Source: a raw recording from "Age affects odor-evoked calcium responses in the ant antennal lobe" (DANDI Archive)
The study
The authors image calcium in the antennal lobe of living clonal raider ant workers (Ooceraea biroi) during odour stimulation, to ask whether odour coding differs between ants about two weeks old (nurse-like) and two months old (forager-like). The odours are five general odorants and two alarm pheromones at 3% or 48% in paraffin oil, plus the oil alone.

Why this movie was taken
It is one recording of many in that comparison, not chosen for what it shows. A 60-day-old clonal line B female received 48% ethylpyrazine, a general odorant, triggered from 2.4 to 7.4 s. GCaMP6s (brighter when calcium rises) is in Orco-positive olfactory sensory axons in the glomeruli. Two-photon, right antennal lobe; up is lateral, right anterior. Top row: mean of 4 planes 25-70 µm deep; bottom row: mean of 4 planes 85-130 µm deep. Left: fluorescence, contrast set per row. Right: change from the mean of the first 3 volumes (dark grey none, brighter a rise, black a fall). 40 volumes, 1.21 s apart, 0 to 47.18 s; 0.385 µm per pixel. Glomeruli outside these planes are missed. Aligned in x and y only: depth shifts can cause flicker or lobe-wide mottling, and bleaching slow dimming.

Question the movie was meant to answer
Does fluorescence in the antennal lobe change around the ethylpyrazine stimulus in this older ant, and if so where, when and for how long?

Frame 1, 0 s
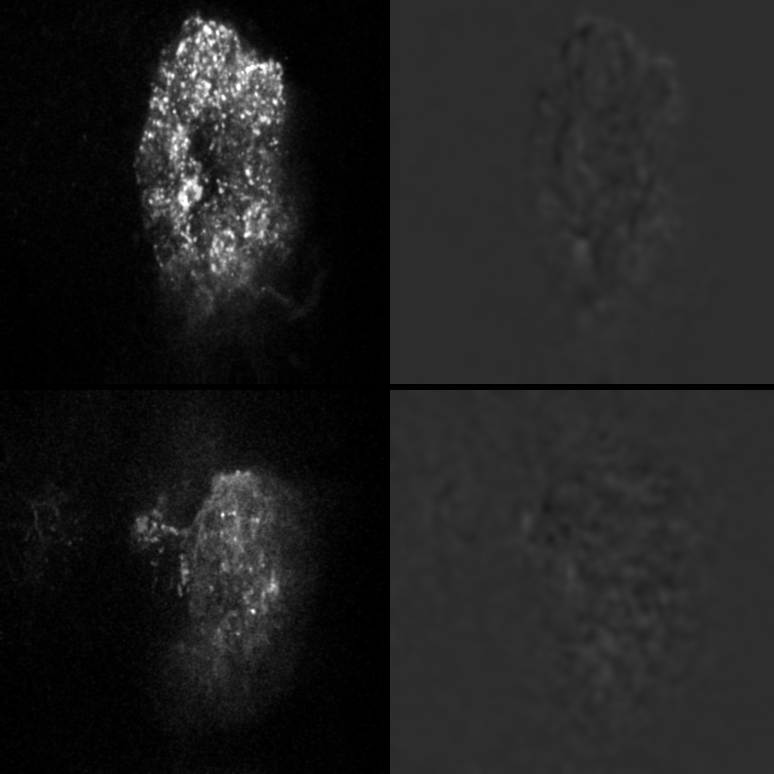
The system is the right antennal lobe, the first odour relay in the ant's brain, seen through the axon endings of its olfactory sensory neurons. These neurons have their cell bodies in the antenna, where an odorant receptor paired with the co-receptor Orco opens a cation channel when it binds odorant. In Drosophila, axons from neurons sharing a receptor converge on the same glomerulus, and the same is expected here; female ants of different species have 270 to 500 glomeruli (PMC11160473). Spikes reaching the terminals open calcium channels, which drives transmitter release onto projection neurons and local interneurons. GCaMP6s therefore reports input to the lobe, not its output.

In the shallow planes, labelled terminals form a punctate shell of packed glomeruli around a darker centre, probably neuropil that these axons do not enter. Deeper, the axons fill a more diffuse mass, with a small arborised cluster tethered to its posterior side by a thin process.

Ethylpyrazine is due at 2.4 s, and the test is whether an old ant's axons respond in a few glomeruli or many. No glomerulus stands out from the fine mottling of the change maps, but this volume is itself part of the baseline, so the flat map cannot show that the axons are silent. GCaMP6s is visible even at rest, so bright puncta reflect sensor amount as well as calcium, not necessarily activity.

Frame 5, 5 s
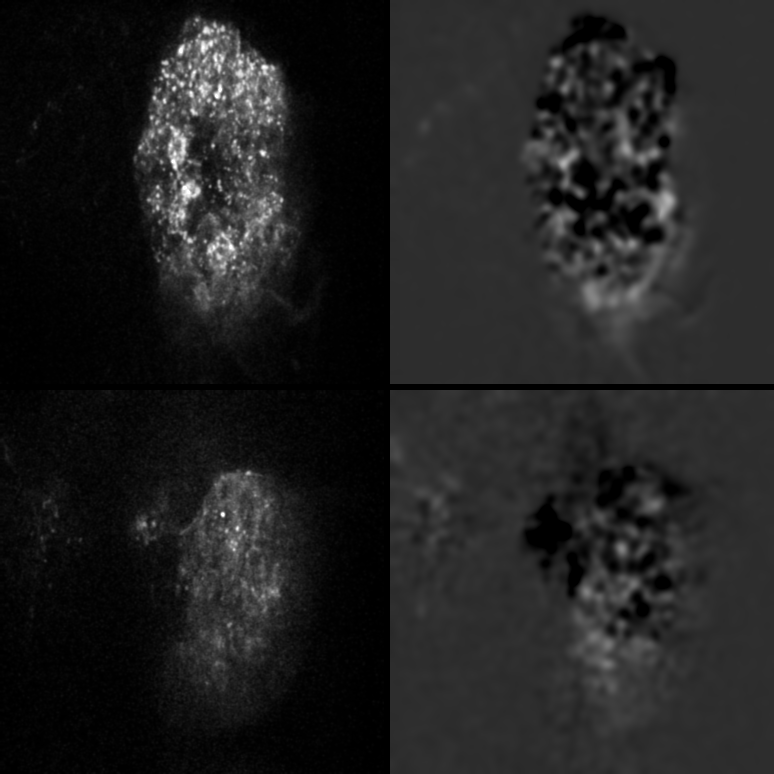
The lobe appears to have shifted in depth shortly after odour onset, so most of this change is probably movement rather than axon calcium. The axons are unchanged up to 2.4 s. At about 3.6 s the deep planes begin to darken, and by 4.8 s, after the largest single jump, rises and falls lie side by side through both depths. The anatomy changes too: shallow puncta are replaced, the posterior cluster and its process fade, and fine processes farther posterior come into view. A calcium fall would dim terminals in place, without exchanging one set for another. The ant's muscles or haemolymph pressure probably moved the brain, perhaps as a reaction to ethylpyrazine, though one coincidence cannot show that. In another ethylpyrazine recording from this ant the shallow lobe hardly shifted at this time, so such a jump is not a fixed part of its response.

Real sensory input cannot yet be separated from displacement. The shallow lobe brightens along its medial margin from 3.6 s and at its anterior margin by 4.8 s, but both rises accompany the jump. In the deep lobe, axons at the anterolateral corner are about 30% brighter at 4.8 s, a rise no larger than the mottling around it.

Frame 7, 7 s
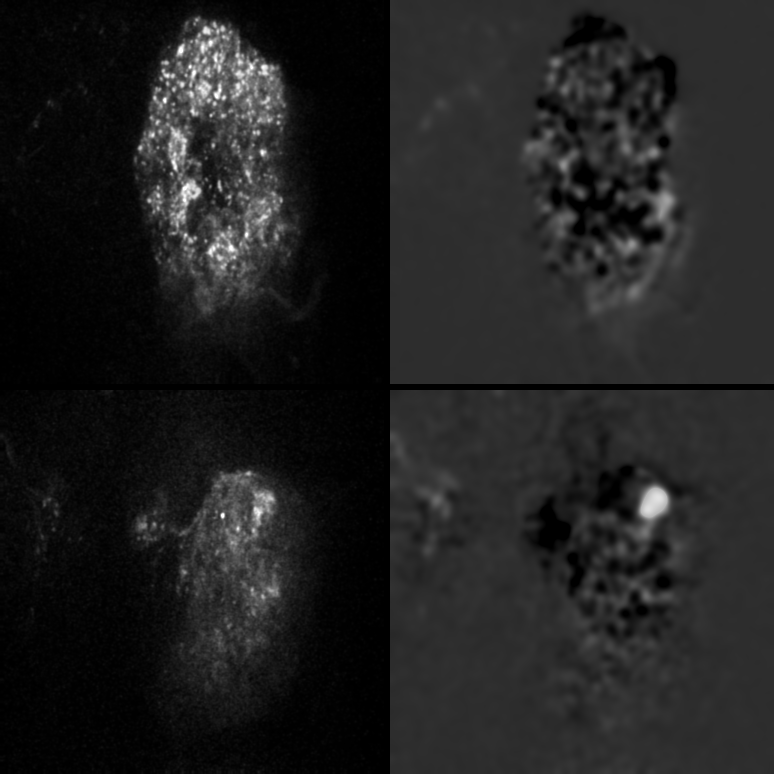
Olfactory sensory axons in one compact patch, at the anterolateral corner of the deep lobe, are now probably responding to ethylpyrazine with rising calcium. Their fluorescence is about 30% above baseline at 4.8 s, about 80% by 6 s and about 160% by 7.3 s, still within the odour pulse, and a clump of terminals lights up where none stood out before. Its rounded, sharply bounded shape suggests one glomerulus, or perhaps two neighbours, receiving axons from neurons sharing a receptor.

Movement explains this poorly: the patch grows while the surrounding tissue keeps its pattern and the medial deep rise fades, as if the lobe were partly settling back. In another ethylpyrazine recording from this ant, with far less early movement of the shallow lobe, axons in the same place brighten over the same seconds. The lag after the trigger probably combines odour delivery, calcium build-up and slow GCaMP6s.

The shallow medial margin fades while odour is still being delivered, as displacement would. The shallow anterior margin stays about 60 to 80% brighter, but terminals there do not brighten in the ant's other ethylpyrazine recording, so they too have probably moved into the imaged planes. No shallow glomerulus shows a convincing rise, so the visible response is sparse.

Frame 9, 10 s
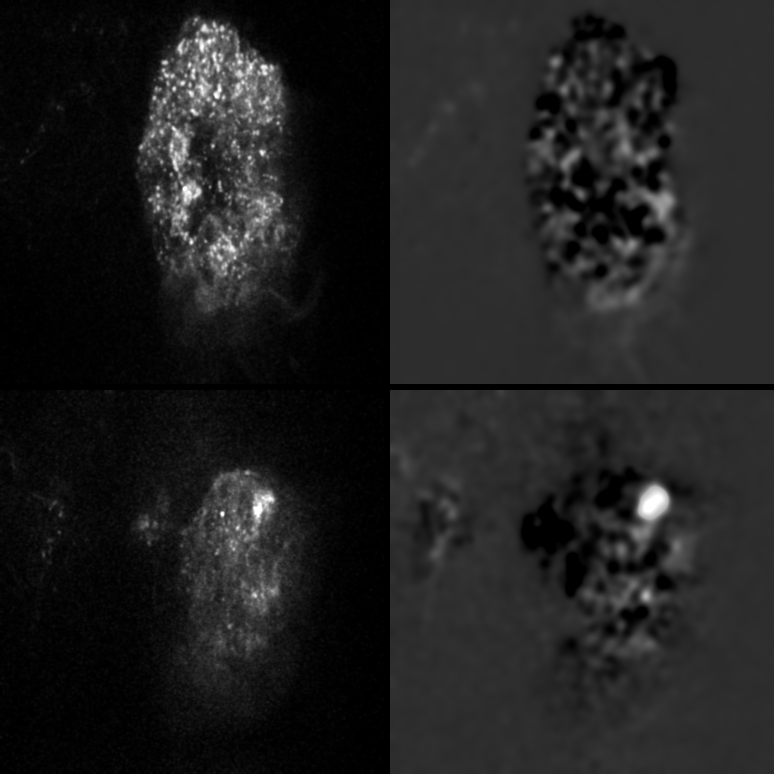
The responding axons at the anterolateral corner of the deep lobe gain still more calcium after ethylpyrazine shuts off at 7.4 s. Their fluorescence climbs from about 2.6 times baseline at 7.3 s to over three times at 8.5 s and nearly four times at 9.7 s. A short tail extends posteromedially from the rounded patch at 8.5 s and weakens at 9.7 s, but the response has not spread across the lobe.

The lobe itself is still moving: the posterior cluster and its process are partly back at 8.5 s, then fade again by 9.7 s, and the tail weakens with them. The patch stays bright through both positions, which strengthens the case for a real calcium rise, although a depth shift could account for part of its last gain.

Slow GCaMP6s decay would delay a fall, but it would not by itself keep the signal climbing. Odorant lingering around the antenna or slow receptor shut-off is probably still driving these neurons.

A second group of axons, in the mid-deep lobe near its anterior side, is now probably responding too. It is about 50 to 60% brighter than baseline while the tissue around it is not, and in another ethylpyrazine recording from this ant a ring-shaped glomerulus brightens in the same place over the same seconds. No shallow glomerulus clearly joins in.

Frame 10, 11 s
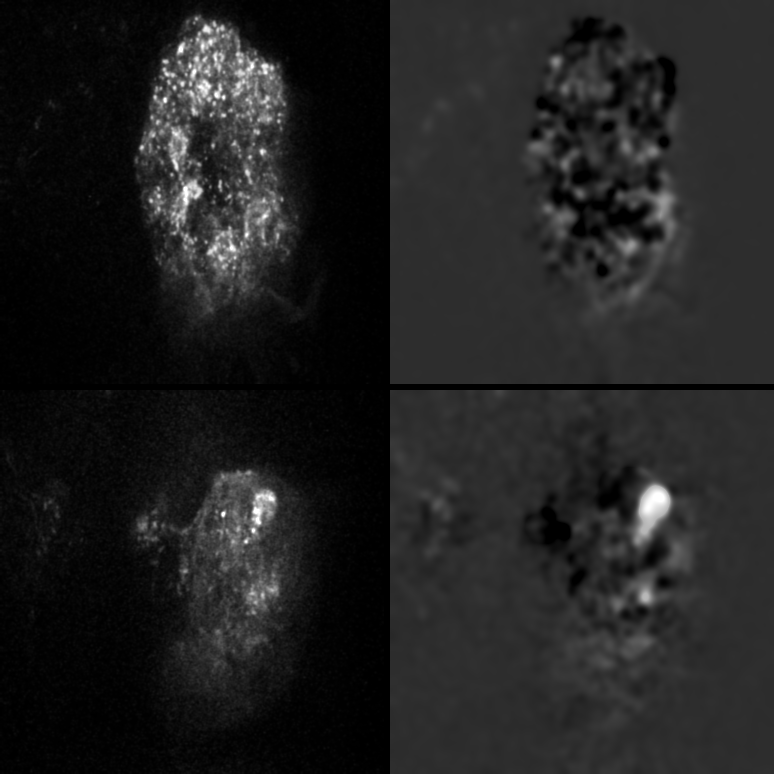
The responding axons keep high calcium about 3.5 s after ethylpyrazine ends, and the active territory looks longer: the tail that was present at 8.5 s and weak at 9.7 s returns longer and brighter, tapering posteromedially from the rounded patch. Patch and tail together measure about 13 by 7 µm at half their peak rise. In the fluorescence, labelled terminals outline a small ring or hook with a dimmer middle, as expected if these axons mostly fill a glomerulus's rim. The tail may be a second, neighbouring glomerulus or the axon bundle entering the first.

The lobe is also moving back toward its starting depth, since the posterior cluster and its process reappear and the deep falls shrink. That return could have brought already active terminals into the imaged planes, so the tail need not be newly recruited. The main patch survives another shift, which again favours real calcium.

The axons in the mid-deep lobe near its anterior side are now about 80% above baseline, and they stay bright as the mottling around them fades. That supports a second, weaker input. Because the same glomerulus also brightens in this ant when it receives the alarm pheromone 4-methyl-3-heptanol, it is either broadly tuned or sensitive to something the deliveries share, such as solvent or airflow. Shallow glomeruli remain without a clear response.

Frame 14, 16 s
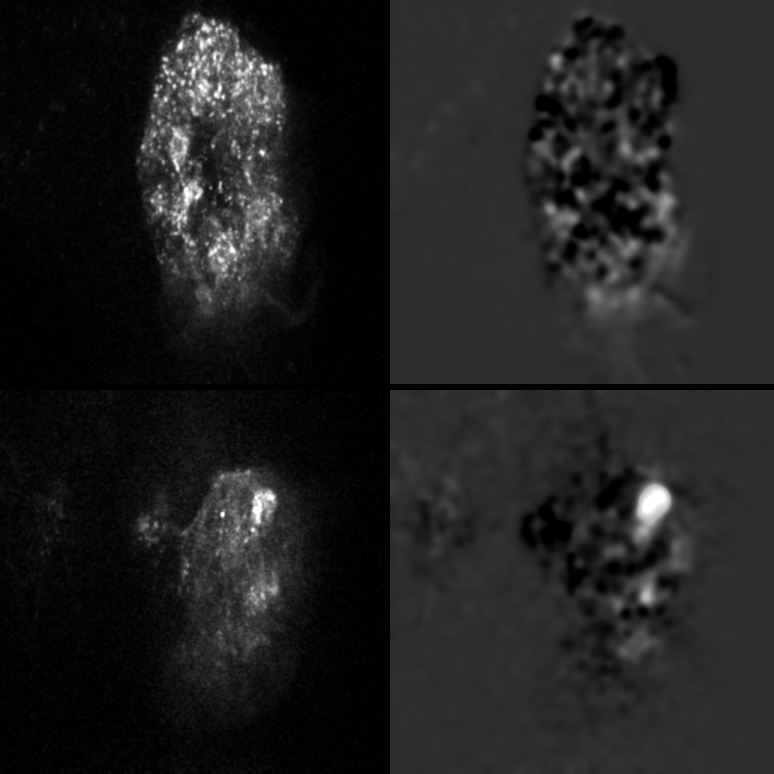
Sensory axons in the anterolateral deep patch are still holding high calcium at about 16 s, more than 8 s after ethylpyrazine ended. Their fluorescence is nearly four times baseline, with no fall since 12 s, and their active area has not visibly shrunk. Purified GCaMP6s loses half its signal within about 0.8 s of calcium removal at 20 °C (PMC5138832), so the sensor alone should not hold the signal up this long. Continuing input is more likely, perhaps from odorant retained at the antenna or receptor neurons that keep firing, or slow calcium clearance from the terminals. Receptor-neuron axons in Drosophila also show calcium changes that outlast the odour (PMC5960692).

The tail dims and shortens at about 13 s, just as the posterior cluster weakens again. The lobe's return toward its starting depth has therefore partly reversed, and the tail's dimming need not be falling calcium.

The axons in the mid-deep lobe near its anterior side also stay raised, by about 70 to 80%, in the same place through these shifts. At the shallow lobe's medial edge, a paired rise and fall along a thin process looks like displacement. No shallow glomerulus clearly responds.

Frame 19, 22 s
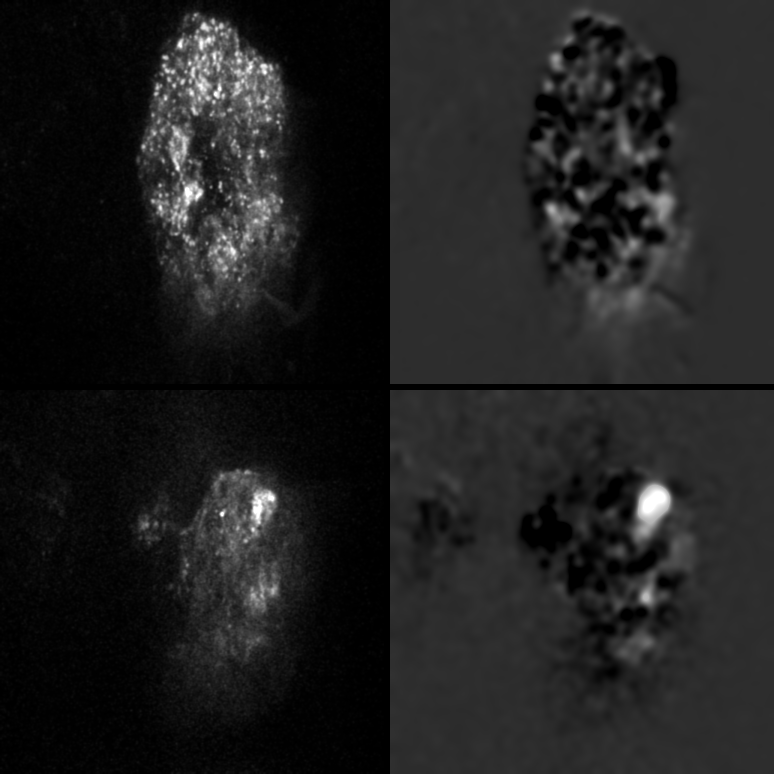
Sensory axons in the anterolateral deep patch are still holding raised calcium at about 22 s, nearly 15 s after ethylpyrazine ended, with no clear decline in their labelled terminals. GCaMP6s unbinding alone should have let the signal fall by now, so odorant retained at the antenna or prolonged receptor firing is more likely, with slow calcium clearance also possible. Because the lobe has not returned fully to its starting depth, a static offset could add to this plateau. It is unlikely to explain most of it, since the same axons hold a similar plateau in another ethylpyrazine recording from this ant, in which the shallow lobe barely moves over this period.

The tail's extent now looks governed mainly by depth. It is shortest at 17 s, when the posterior cluster is weakest, lengthens from 18 to 21 s as the cluster partly recovers and the shallow medial rise fades, then shortens at 22 s as both reverse. Calcium would not be expected to track tissue position this way, although the tail's axons are probably active.

The axons in the mid-deep lobe near its anterior side also stay about 70 to 80% above baseline, so a second, weaker input is being sustained. No shallow glomerulus joins in.

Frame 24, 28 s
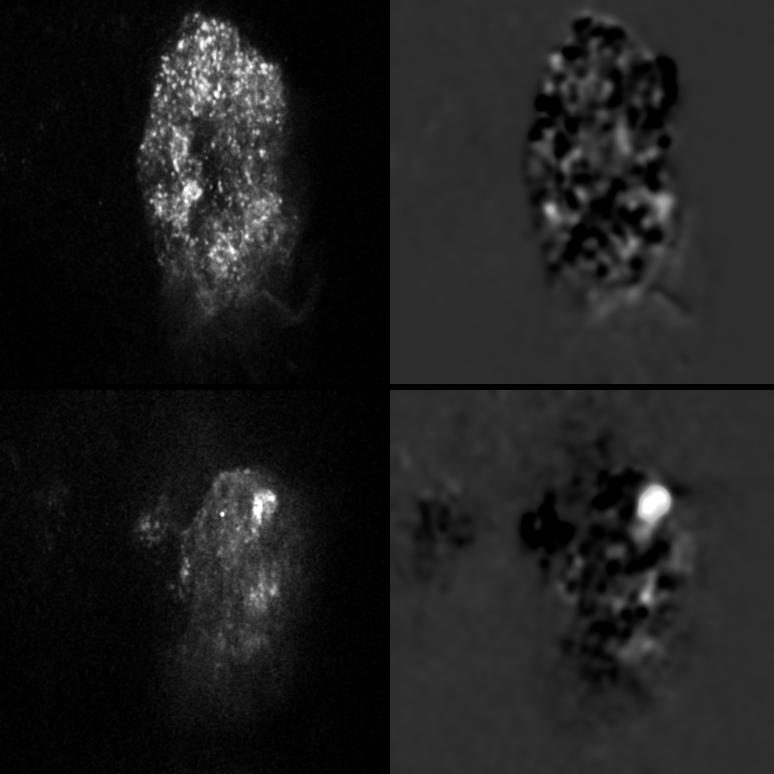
The sensory axons in the anterolateral deep patch still show no clear fall at 28 s, more than 20 s after ethylpyrazine ended. Their terminals are about four times as bright as at the start, and the patch keeps the same rounded territory. A plateau this long outlasts GCaMP6s unbinding, so something must be sustaining it, probably retained odorant or prolonged receptor firing. But the lobe has not regained its starting depth: the posterior cluster is still dim and the same mottling remains. Part of the plateau may therefore be brighter terminals now sitting in the imaged planes, and the response's true duration cannot be read from this patch alone.

Small depth changes continue. The tail lengthens at 23 s, then shortens through 28 s, while the haze at the shallow lobe's medial edge weakens, returns at 25 s and weakens again. The weaker response in the mid-deep lobe near its anterior side holds at about 60 to 70% above baseline, and no new glomerulus is recruited at either depth.

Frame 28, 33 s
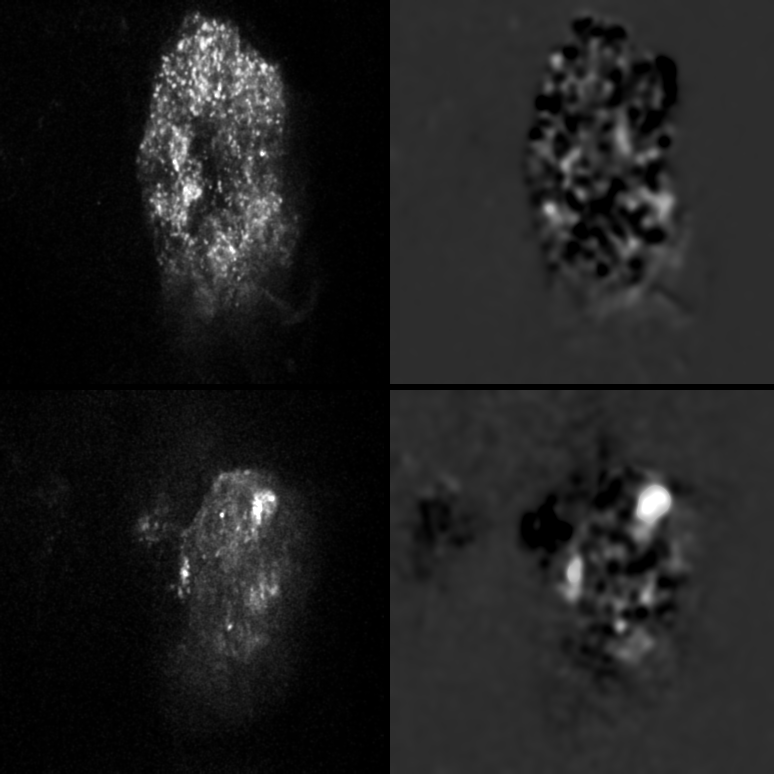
Sensory axons at the posterior margin of the deep lobe, just medial to the tethered cluster, are now probably raising their calcium, more than 20 s after ethylpyrazine ended. Their terminals, already faintly visible at 28 s, brighten in place by 31 s and more strongly by 33 s, forming an elongated patch. Movement does not explain this easily: the shallow lobe shifts at 29 to 30 s and largely regains its 28 s pattern at 31 s, just as these axons begin to stand out, while the posterior cluster stays dim. A local depth change remains possible.

So late an onset argues against a direct response to the odour pulse. Spontaneous receptor firing, a stray odour or altered presynaptic control are possible, but the movie cannot separate them.

The anterolateral patch remains high, without clear decay. A small punctum in the medial deep lobe also brightens from about 29 s, perhaps a single terminal moving into focus. No shallow glomerulus clearly responds.

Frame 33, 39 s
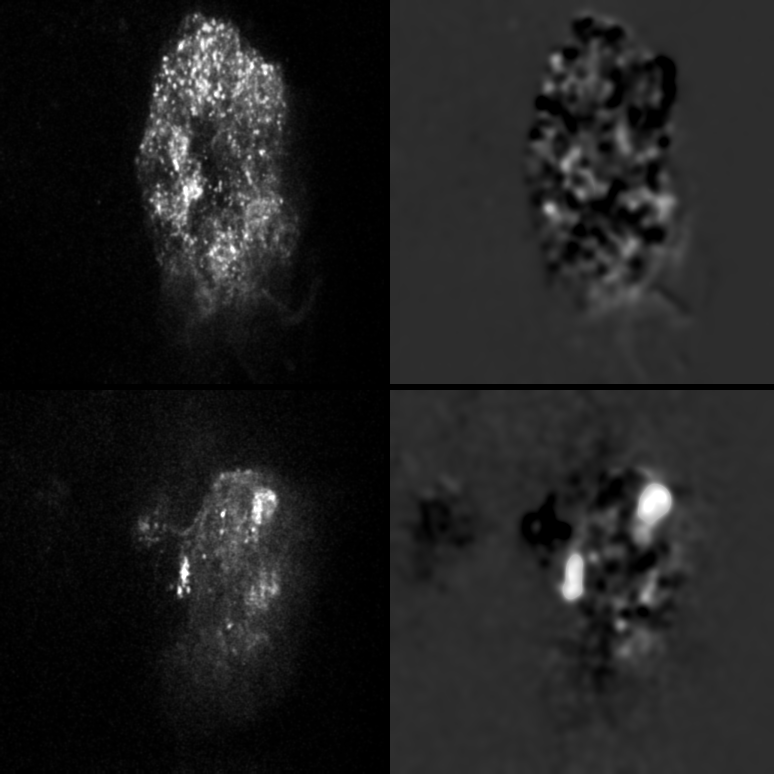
The axons at the posterior margin of the deep lobe keep raising their calcium, quickly to about 35 s and then more slowly. Their rise strengthens from 33 s, and the weaker medial half catches up by about 35 s to form one continuous, sharply bounded rod, about 15 by 4 µm. The fluorescence goes on climbing after 36 s, by roughly a fifth to a quarter of the baseline level in each step at the medial end, although the change map compresses such large rises and looks nearly steady. The same terminals brighten in place, as expected if more of one glomerulus's sensory axons become active, though two neighbours are possible.

The lobe's small shifts argue for real calcium here: haze at the shallow medial margin swells at 36 s and fades by 39 s, while the rod climbs throughout. A slow local depth drift is not excluded. With a climb of several seconds and no odour pulse, the trigger remains unknown. This site can be driven by odour, since in another recording from this ant it brightens during a pulse of 4-methyl-3-heptanol. A stray or lingering odour is therefore possible, as is sustained receptor firing.

The anterolateral axons stay high more than 30 s after ethylpyrazine ended, perhaps slightly weaker by 39 s, but that difference is too small to call recovery. No shallow glomerulus clearly joins in.

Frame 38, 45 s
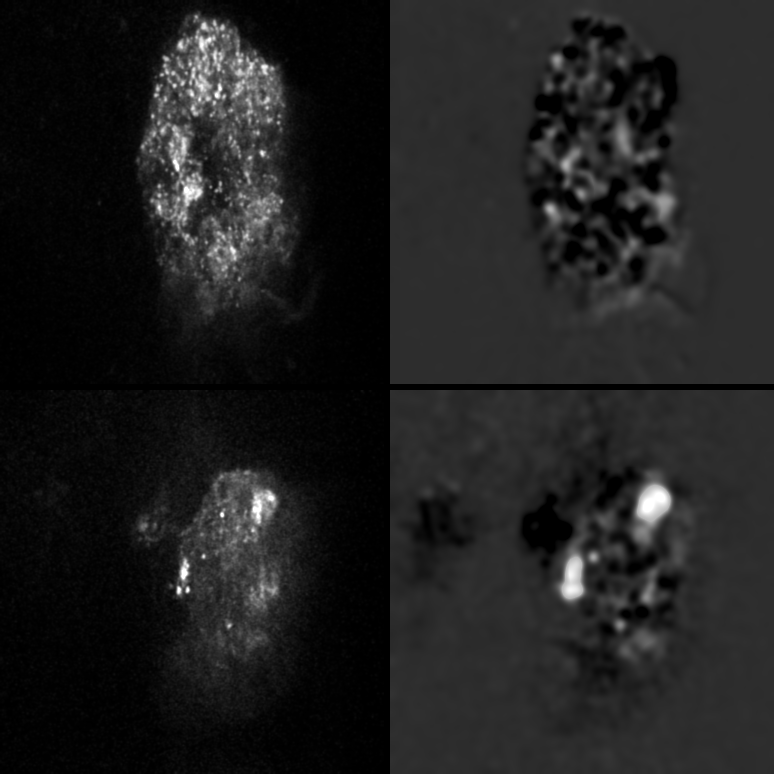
The axons at the posterior margin of the deep lobe remain strongly active; a partial dimming here is probably caused mostly by a depth shift rather than falling calcium. Their rod-shaped territory is brightest at about 40 s, then in a single step at 41 s both its lateral and medial halves lose about a fifth of their rise, and they vary around that lower level to 45 s. The lateral half looks narrower and its clump of terminals less continuous, but the medial end has dimmed as much, so there is no sign of two axon groups with different timing. The shallow medial haze swells, the posterior cluster darkens and the deep lobe as a whole loses about 5% of its light at the same step, as movement would produce. Some waning of receptor firing cannot be excluded.

The anterolateral axons remain high nearly 38 s after ethylpyrazine ended. Their tail is a little weaker at 41 s, but that part has followed tissue position before, so recovery is not shown. A punctum just anterior to the rod becomes clearer at 44 to 45 s, possibly by moving into focus. The shallow medial haze fades again, and no shallow glomerulus clearly responds.

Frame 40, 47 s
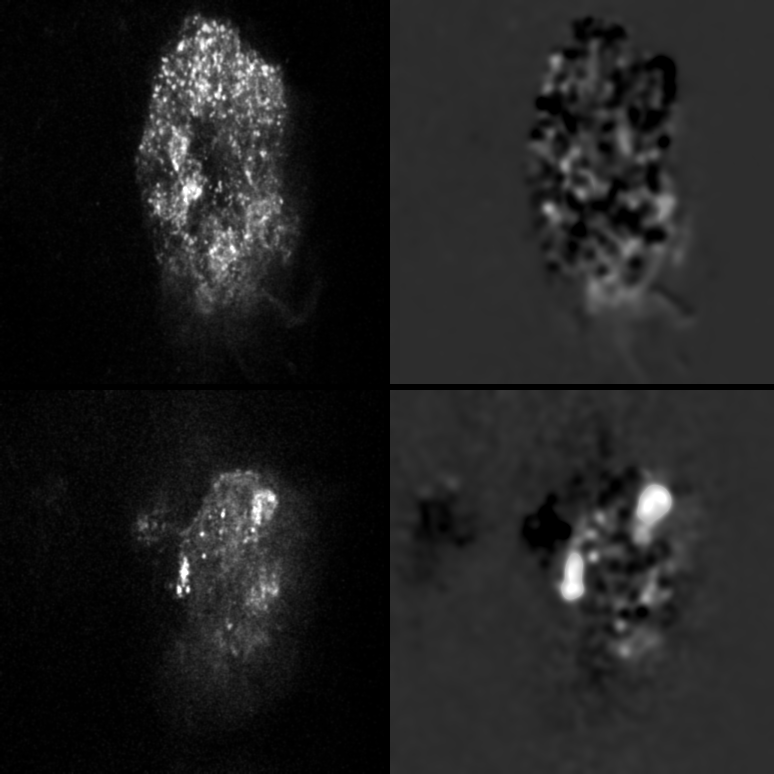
Sensory axons in both bright deep patches still hold raised calcium as the recording ends, about 40 s after ethylpyrazine stopped. The rod at the posterior margin regains its brightness along both halves at 46 to 47 s, to at least the level seen at 40 s, and its terminals form a more continuous clump again. The anterolateral tail also strengthens, haze swells at the shallow medial margin, and puncta appear in a row near the rod, so a depth shift probably moved labelled terminals back into view, although renewed firing could contribute.

The best-supported odour response is sparse: one deep anterolateral glomerulus, perhaps two, rising during the pulse, with a weaker response in a mid-deep glomerulus near the anterior side that is still about 50 to 60% above baseline. Both sites also brighten in another ethylpyrazine recording from this ant. The anterolateral core has lost perhaps a fifth of its greatest rise, but the patch as a whole has barely dimmed. Its true duration stays open, because recovery was never seen and the lobe never regained its starting depth. The rod came too late to be a simple response to the pulse, and no shallow glomerulus clearly responded.

